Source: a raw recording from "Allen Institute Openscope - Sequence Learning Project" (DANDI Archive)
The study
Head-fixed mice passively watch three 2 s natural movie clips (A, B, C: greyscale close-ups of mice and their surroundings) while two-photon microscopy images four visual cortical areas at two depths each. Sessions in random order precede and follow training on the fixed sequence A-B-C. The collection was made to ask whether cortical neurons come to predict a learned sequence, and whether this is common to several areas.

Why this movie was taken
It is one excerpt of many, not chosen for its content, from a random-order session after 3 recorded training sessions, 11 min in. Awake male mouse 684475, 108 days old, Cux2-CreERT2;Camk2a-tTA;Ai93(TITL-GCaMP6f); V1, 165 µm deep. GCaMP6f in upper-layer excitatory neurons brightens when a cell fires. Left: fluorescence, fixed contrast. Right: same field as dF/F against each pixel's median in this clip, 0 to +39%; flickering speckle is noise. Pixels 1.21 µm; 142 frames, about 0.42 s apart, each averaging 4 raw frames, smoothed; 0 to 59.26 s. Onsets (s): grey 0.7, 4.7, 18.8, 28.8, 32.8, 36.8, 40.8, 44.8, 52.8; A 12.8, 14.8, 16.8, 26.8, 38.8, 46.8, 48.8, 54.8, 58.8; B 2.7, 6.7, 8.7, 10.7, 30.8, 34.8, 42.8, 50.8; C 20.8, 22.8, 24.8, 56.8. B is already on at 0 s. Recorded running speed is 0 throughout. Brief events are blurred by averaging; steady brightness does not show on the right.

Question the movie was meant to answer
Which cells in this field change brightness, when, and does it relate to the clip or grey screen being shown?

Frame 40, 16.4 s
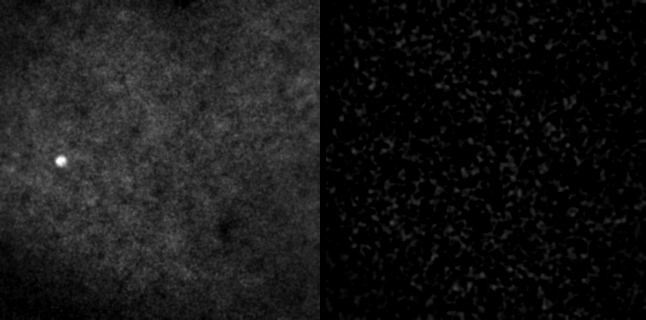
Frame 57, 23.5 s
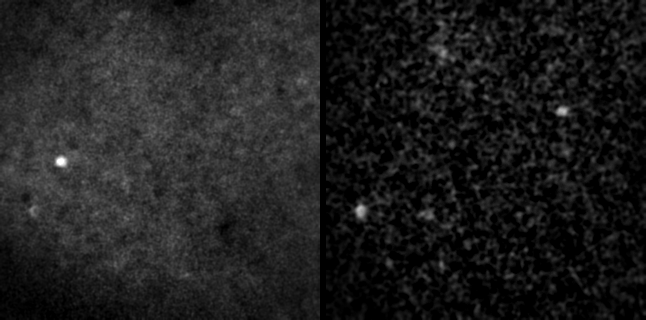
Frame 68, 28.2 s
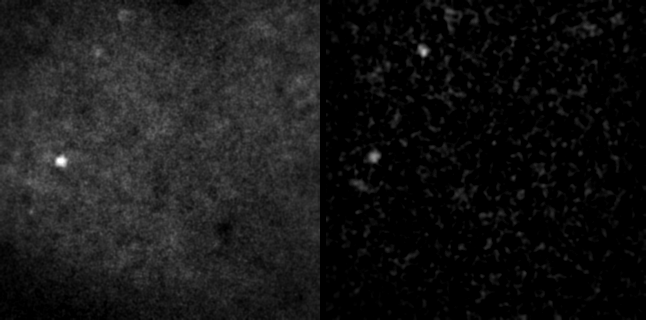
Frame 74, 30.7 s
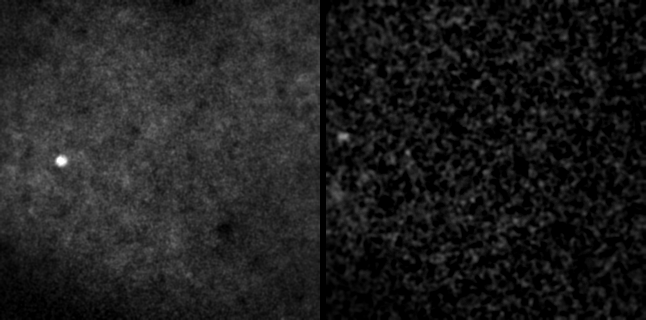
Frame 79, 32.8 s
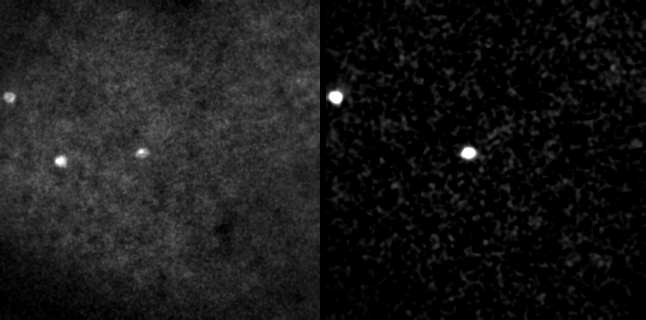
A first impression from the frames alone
A-onset response may depend on what came before: present after grey or C, mostly absent after A or B. From the notes, the cell is clearly lit at 15.1, 27.3, 39.1, 47.1, 55.1 and 59.3 s. Set against the onset list, A after grey gives 3 of 3 and A after C gives 2 of 2, while A after A gives 1 of 3 and A after B gives 0 of 1. The 'six of nine' reliability may therefore hide context dependence. Inference: adaptation when A repeats is the simplest reading. Another is sensitivity to the change of image, and C to A is also the wrap-around transition if the trained A-B-C sequence was looped. Counts are tiny, the grouping was chosen after the fact, and the response is close to noise.

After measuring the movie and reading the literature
One neuron marks clip A whatever came before
A faint mouse visual-cortex neuron brightened at all nine showings of clip A in this minute, including three thought to be missed, and following the same spot the next day did not support the idea that the preceding image decides whether it responds.

First, what could not be tested: the whole session, split by the clip before A, before and after training. This report covers one cell, nine A clips here and 13 more in two other movies of the same mouse.

The first reader proposed that an upper-central V1 neuron answers clip A after grey or C but is mostly silent after A or B. The cell is real: a soma-sized spot at (127, 98) px lights in the first frame after A at the six listed times, with the image stable to about 0.1 px.

The silence is not confirmed. Measured as soma minus surround, all 9 A onsets gave 2.0 to 7.4 noise SD, and none of 21 non-A onsets exceeded 0.9. Since the spot could have been placed to favour the weak clips, I placed it using only the six visible frames: the three 'missed' clips still average 2.3 SD, which 0 of 1000 random regions matched. This meets the reader's own refutation condition. In the display, visible clips peak at 90 or more and missed ones at 42 to 80, so a continuum was cut by eye.

As amplitudes, grey/C against A/B is 3.96 against 3.58 (p=0.44). The medians do lean the reader's way (4.1 against 2.45), and two of three repeats are weak; but the strongest response of the minute follows another A.

The next-day movie of the same field is the best check. The spot is A-tuned there more than nearly all of 1000 random regions (p=0.001). A after A gave 7.3 and 10.3, A after C 3.7, A after grey 22.1, and A after B 1.2, 2.6 and 6.0. A week earlier, with no training on record, A after C ranged from 0.1 to 6.2 and A after grey gave 0.4. The proposed order does not repeat (held-out p=0.36). That this is one neuron is inferred from registration and tuning.

The best reading is a clip-A neuron with large trial-to-trial gain. The cause of that gain is untested. Averaging four raw frames may add to it: the A-after-B response is spread over three frames and its sum is ordinary. Time-locked movie responses with unstable gain are known in mouse V1 (PMC8397750), across weeks; what is left is another example. Mild adaptation remains possible.

A weaker response after B looked suggestive, but it was chosen after looking and, corrected for five groupings, gives p=0.07 after training and 0.24 over all three movies. No source paper was found, and the record reports nothing on this.

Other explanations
1. Adaptation when A repeats. For: 2 of 3 main-movie A>A are weak, and on day 109 A>A 10.3 follows grey>A 22.1. Against: the first repeat in the main movie (7.4) and the first on day 109 (7.3) exceed the A just before each (2.0; 3.7). Non-repeat over repeat, three movies, p=0.73 one-sided. As main cause about 12%; mild adaptation on top of gain remains possible.

2. Expectation from the looped sequence (C>A). C>A is 4.1, 4.1, 3.7 after training and 0.1-6.2 with no training on record; C versus the rest p=0.29. About 2%. The decisive contrast over the whole session could not be run.

3. Sensitivity to a change of image. Same evidence as adaptation against it; a repeat also jumps from last to first image (inference). About 3%.

4. Excerpting, averaging or projection. Averaging 4 raw frames can dilute a short event: B>A has the shortest lag (0.23 s) and its three-frame sum, 3.9, is above two of three grey>A (2.7, 3.1). Lag and amplitude are not correlated overall (Spearman 0.28, p=0.47). dF/F display scaling and the small excerpt (9 A clips) help create the apparent pattern. The single imaging plane is not a time projection.

5. Noise or motion: rejected for the A drive.

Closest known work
Nearest: PMC8397750 (opened for passages): mouse V1 responses to a repeated natural movie are sparse episodes, precise in time but unstable in gain across weeks; its abstract also calls trial-to-trial variability within a session well known. Same: V1, awake two-photon imaging, time-locked episode, variable gain. Differs: one long-term movie rather than 2 s clips in random order. Left as new: only another single-cell example.

PMC12803279 (opened): strong stimulus-specific adaptation and context effects in V1 with gratings in AAAA-B sequences. Differs in stimulus; its repeat suppression is not reliable in this one cell.

PMC9981605 (opened): adaptation plus expectation gain, GCaMP6f, V1, gratings.

PMC10849505 (opened): L2/3 V1 after multi-day ABCD training; omission activity, no significant substitution prediction error. Closest in design; trained sequences are shown intact or altered, not in random order.

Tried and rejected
Yes/no counts were replaced by amplitudes: no significant context effect. Held-out ROI placement: weak responses remain. Frame lag: no correlation. Motion: rejected. 'A after B is weak': fails correction. Population test of repeat versus non-repeat: median -4% at 17 sites in the main movie, only 1-4 usable sites elsewhere, many near noise, so uninformative. A second cell at (141, 56) also fires in A but later and sometimes outside A; it is distinct.

